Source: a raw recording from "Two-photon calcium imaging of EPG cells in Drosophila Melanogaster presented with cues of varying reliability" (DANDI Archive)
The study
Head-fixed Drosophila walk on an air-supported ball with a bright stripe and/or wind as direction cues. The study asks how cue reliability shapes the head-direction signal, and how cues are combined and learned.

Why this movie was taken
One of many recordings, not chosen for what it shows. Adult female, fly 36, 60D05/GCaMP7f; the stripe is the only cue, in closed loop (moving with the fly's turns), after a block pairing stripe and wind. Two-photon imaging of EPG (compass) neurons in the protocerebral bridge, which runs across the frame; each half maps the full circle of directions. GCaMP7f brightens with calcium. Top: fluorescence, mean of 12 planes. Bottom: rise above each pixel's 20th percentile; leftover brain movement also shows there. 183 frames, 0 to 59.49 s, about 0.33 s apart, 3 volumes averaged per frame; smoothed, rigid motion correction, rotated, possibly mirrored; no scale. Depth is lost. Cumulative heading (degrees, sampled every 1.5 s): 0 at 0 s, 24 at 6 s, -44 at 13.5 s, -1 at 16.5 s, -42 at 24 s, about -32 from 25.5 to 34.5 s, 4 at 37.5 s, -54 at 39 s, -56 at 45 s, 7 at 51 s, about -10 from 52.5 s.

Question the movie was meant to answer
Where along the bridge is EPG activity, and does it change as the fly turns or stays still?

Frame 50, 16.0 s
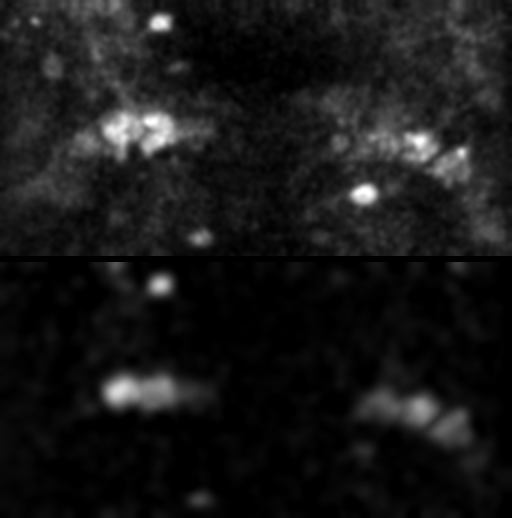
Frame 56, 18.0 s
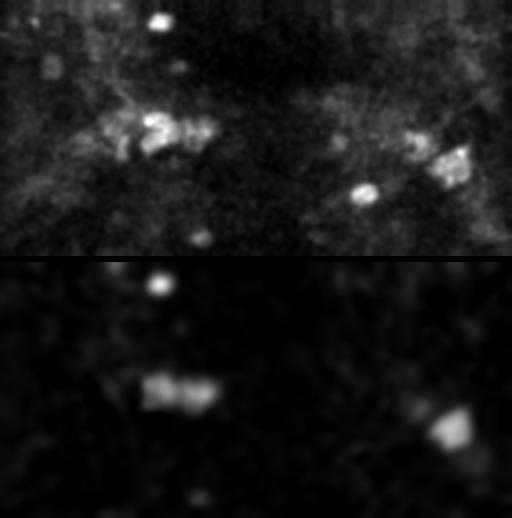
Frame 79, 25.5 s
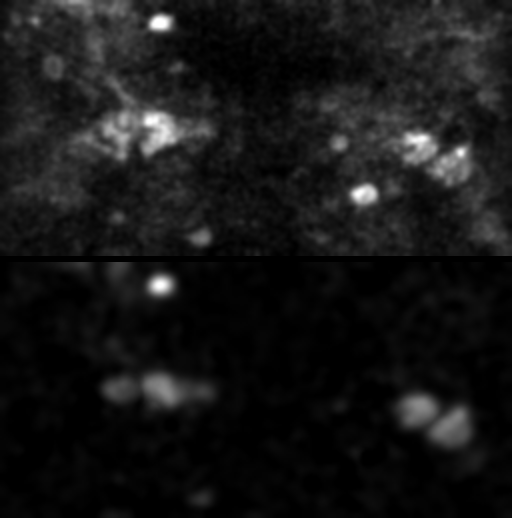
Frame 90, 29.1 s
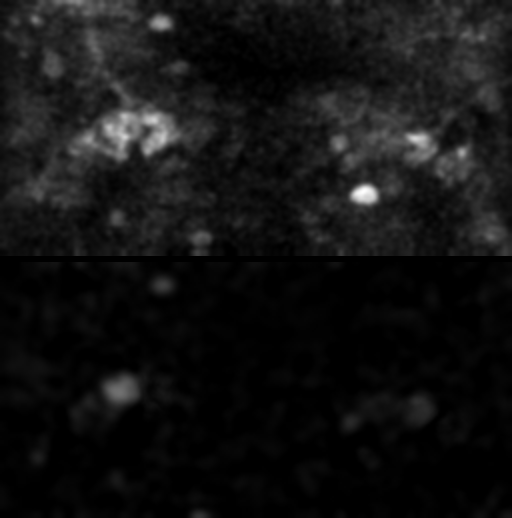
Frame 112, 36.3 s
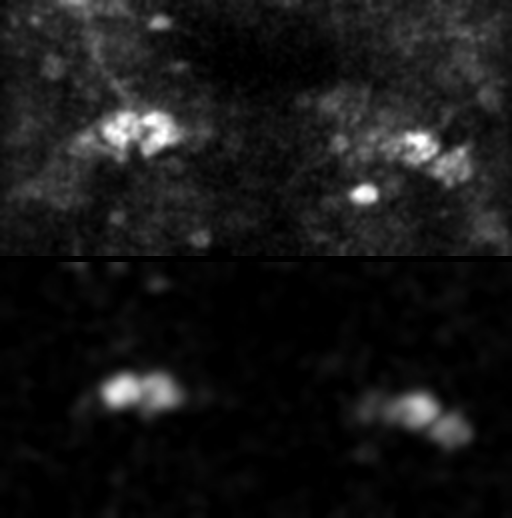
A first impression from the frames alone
A probable single EPG cell body carries a delayed, smoothed copy of one glomerulus's heading signal. Seen: the body is dim at 0-6.5 s. It brightens after the bump reaches the midline-side glomeruli (13.4-15.0 s), stays bright at 18.6-25.5 s, and fades by 27-36 s. It brightens again at 39.2-46.1 s and fades over several seconds after the glomerulus has emptied (47.4-51.0 s). My summary put the correlation at 0.97 with about 2.4 s of smoothing. At 36.3 s the neighbouring glomerulus is strong but the body stays dim, so it follows one glomerulus rather than general activity. Inference: it is a tuned cell body with slow calcium handling, so it holds a short history of recent heading. What the slow somatic calcium does, if anything, is unknown.

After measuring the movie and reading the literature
Compass cell body lags its own bridge signal
In one walking fly, a probable compass-cell body beside the protocerebral bridge brightens when the fly faces one range of directions and fades about a second or more after the matching bridge activity has moved on, as it does in both recordings of that fly; only 3 of 19 bodies measured in four flies passed the same strict test.

Two decisive tests cannot be run here: separating the planes, which would settle axial movement, and labelling the cell. What follows concerns fluorescence in one body, not EPG cell bodies in general.

EPG neurons carry the compass signal to the protocerebral bridge, while their cell bodies lie outside it. One body brightens with the innermost main left glomerulus but fades late. It changes fourfold. An exponential filter of about 2.2 s on that glomerulus raises the correlation from 0.82 to 0.98; a fixed delay reaches only 0.91, so the signal is smoothed. Each half of the clip predicts the other (0.955, 0.981), and shifted data never exceed 0.70. Across this and the same fly's wind movie, the body fell later than the glomerulus in 7 of 7 events. The two bridge halves predict each other with at most 0.2 s of smoothing, and no patch of the glomerulus shares the slowness (0 of 90).

Some measurements cut against this. Pixels clip, though the rim agrees. Neighbours correlate 0.35-0.51 with the body, and nuisance signals explain 58-66% of it; removing them leaves 0.95 and 0.89. The matching glomerulus across the midline fits almost as well, and in the wind movie partly better. A process on the left and regression weights favour the left, so "one glomerulus" is likely, not proven.

Could processing have made it? Averaging three volumes blurs 0.33 s, far below 2 s, and affects glomerulus and body equally. Display clipping is excluded by the rim. Averaging 12 planes could mix depths; subtracting the surround changes nothing (0.98), but a deeper overlap or axial shift remains possible. The one-minute excerpt with most turning gives few events, and the slow constant is correspondingly rough.

Generality is limited. One common rule passed 4 of 27 body-recordings, or 3 of 19 distinct bodies, in 3 of 4 flies: this body in both movies, one in fly 39, and one in fly 41 in one of two movies. Fly 45 gave none of four.

The best reading is an EPG soma with slow somatic GCaMP7f signals. Low membrane for its volume and a nucleus are plausible causes (established knowledge), but neither was tested; indicator saturation or later firing of this one cell could contribute. No function was tested.

Passages found in the source describe analysis within a bridge mask, with nothing on somatic signals. The nearest paper opened reports that Kenyon cell somata retain odour identity after the odour ends. What is left as new is a held-out, quantified lag in a probable compass cell. It mainly warns that somatic and bridge imaging may differ by seconds.

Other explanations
1. Axial movement: not directly testable in a 12-plane mean. Unlikely for the slow signal (about 4%): in-plane residual is at most 1 px, and the relation survives removal of nuisance signals (0.95, 0.89). Against this dismissal, nuisance alone explains 58-66% of variance and neighbours correlate 0.35-0.51.
2. Clipping: about 2%. The unclipped rim and less clipped wind movie agree.
3. General walking activity: about 2%. Summed bridge r 0.39 at best.
4. R_c or another phase-matched glomerulus: about 15-20%. For left: regression weights 146 vs 12 (main) and 45 vs 26 (wind) at tau 2.2 s, and the left-side process. For R_c: better unsmoothed fit and scale transfer in wind.
5. Indicator saturation or use-dependent kinetics: about 20% as a major contributor. Asymmetric filter gains little (0.981 vs 0.979; 0.956 vs 0.945).
6. This cell fires later or longer than other EPG cells sharing the glomerulus: about 10%. No L_d patch shows slow kinetics (0 of 90), but patches are not single cells.
7. Non-EPG cell in 60D05: about 5%. Not tested.

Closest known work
NEAREST: PMC5960692 (Calcium in Kenyon Cell Somata as a Substrate for an Olfactory Sensory Memory, 2018; opened at passages). Same: Drosophila somatic calcium outlasts input, prolonged responses are more frequent in somata than dendrites, and the identity of the past stimulus is retained for seconds. Differs: olfactory cells and odour pulses. Left as new: the same kind of lag in a probable compass cell during continuous heading, fitted against the bridge signal and held out, in one body clearly and 3 of 19 by the common rule.
PMC5440168 (2017; opened at passages): discusses slow indicator decay and somatic electrical recordings of P-EN cells; no EPG somatic calcium in those passages.
PMC12724720 (2025 preprint; opened at passages): images EPG activity; no somatic EPG calcium in those passages.
PMC7188892 and PMC9699699: search entries only, not opened.

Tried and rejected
Pure delay: worse (0.91, 0.88). Reverse model, glomerulus as smoothed body: no gain. Absolute scale from main to wind transfers poorly for L_d (R2 0.43 core, 0.33 rim) and better for R_c (0.79); only correlation transfers well. Free pixel search picked implausible pixels, so it was redone on bridge points with null and cross-validation. My first report called fly 41 probable in both movies with cross-validation 0.74-0.97; in one movie the halves chose different glomeruli, so it counts only in the other. Fly 45 (400,200) has r 0.97 but nearby background 0.88 and inconsistent glomeruli: dropped. Bodies with slow fits at the 8 s limit (for example fly 39 (135,212)) are slow drifts that do not validate. Main (362,194) matches no glomerulus.

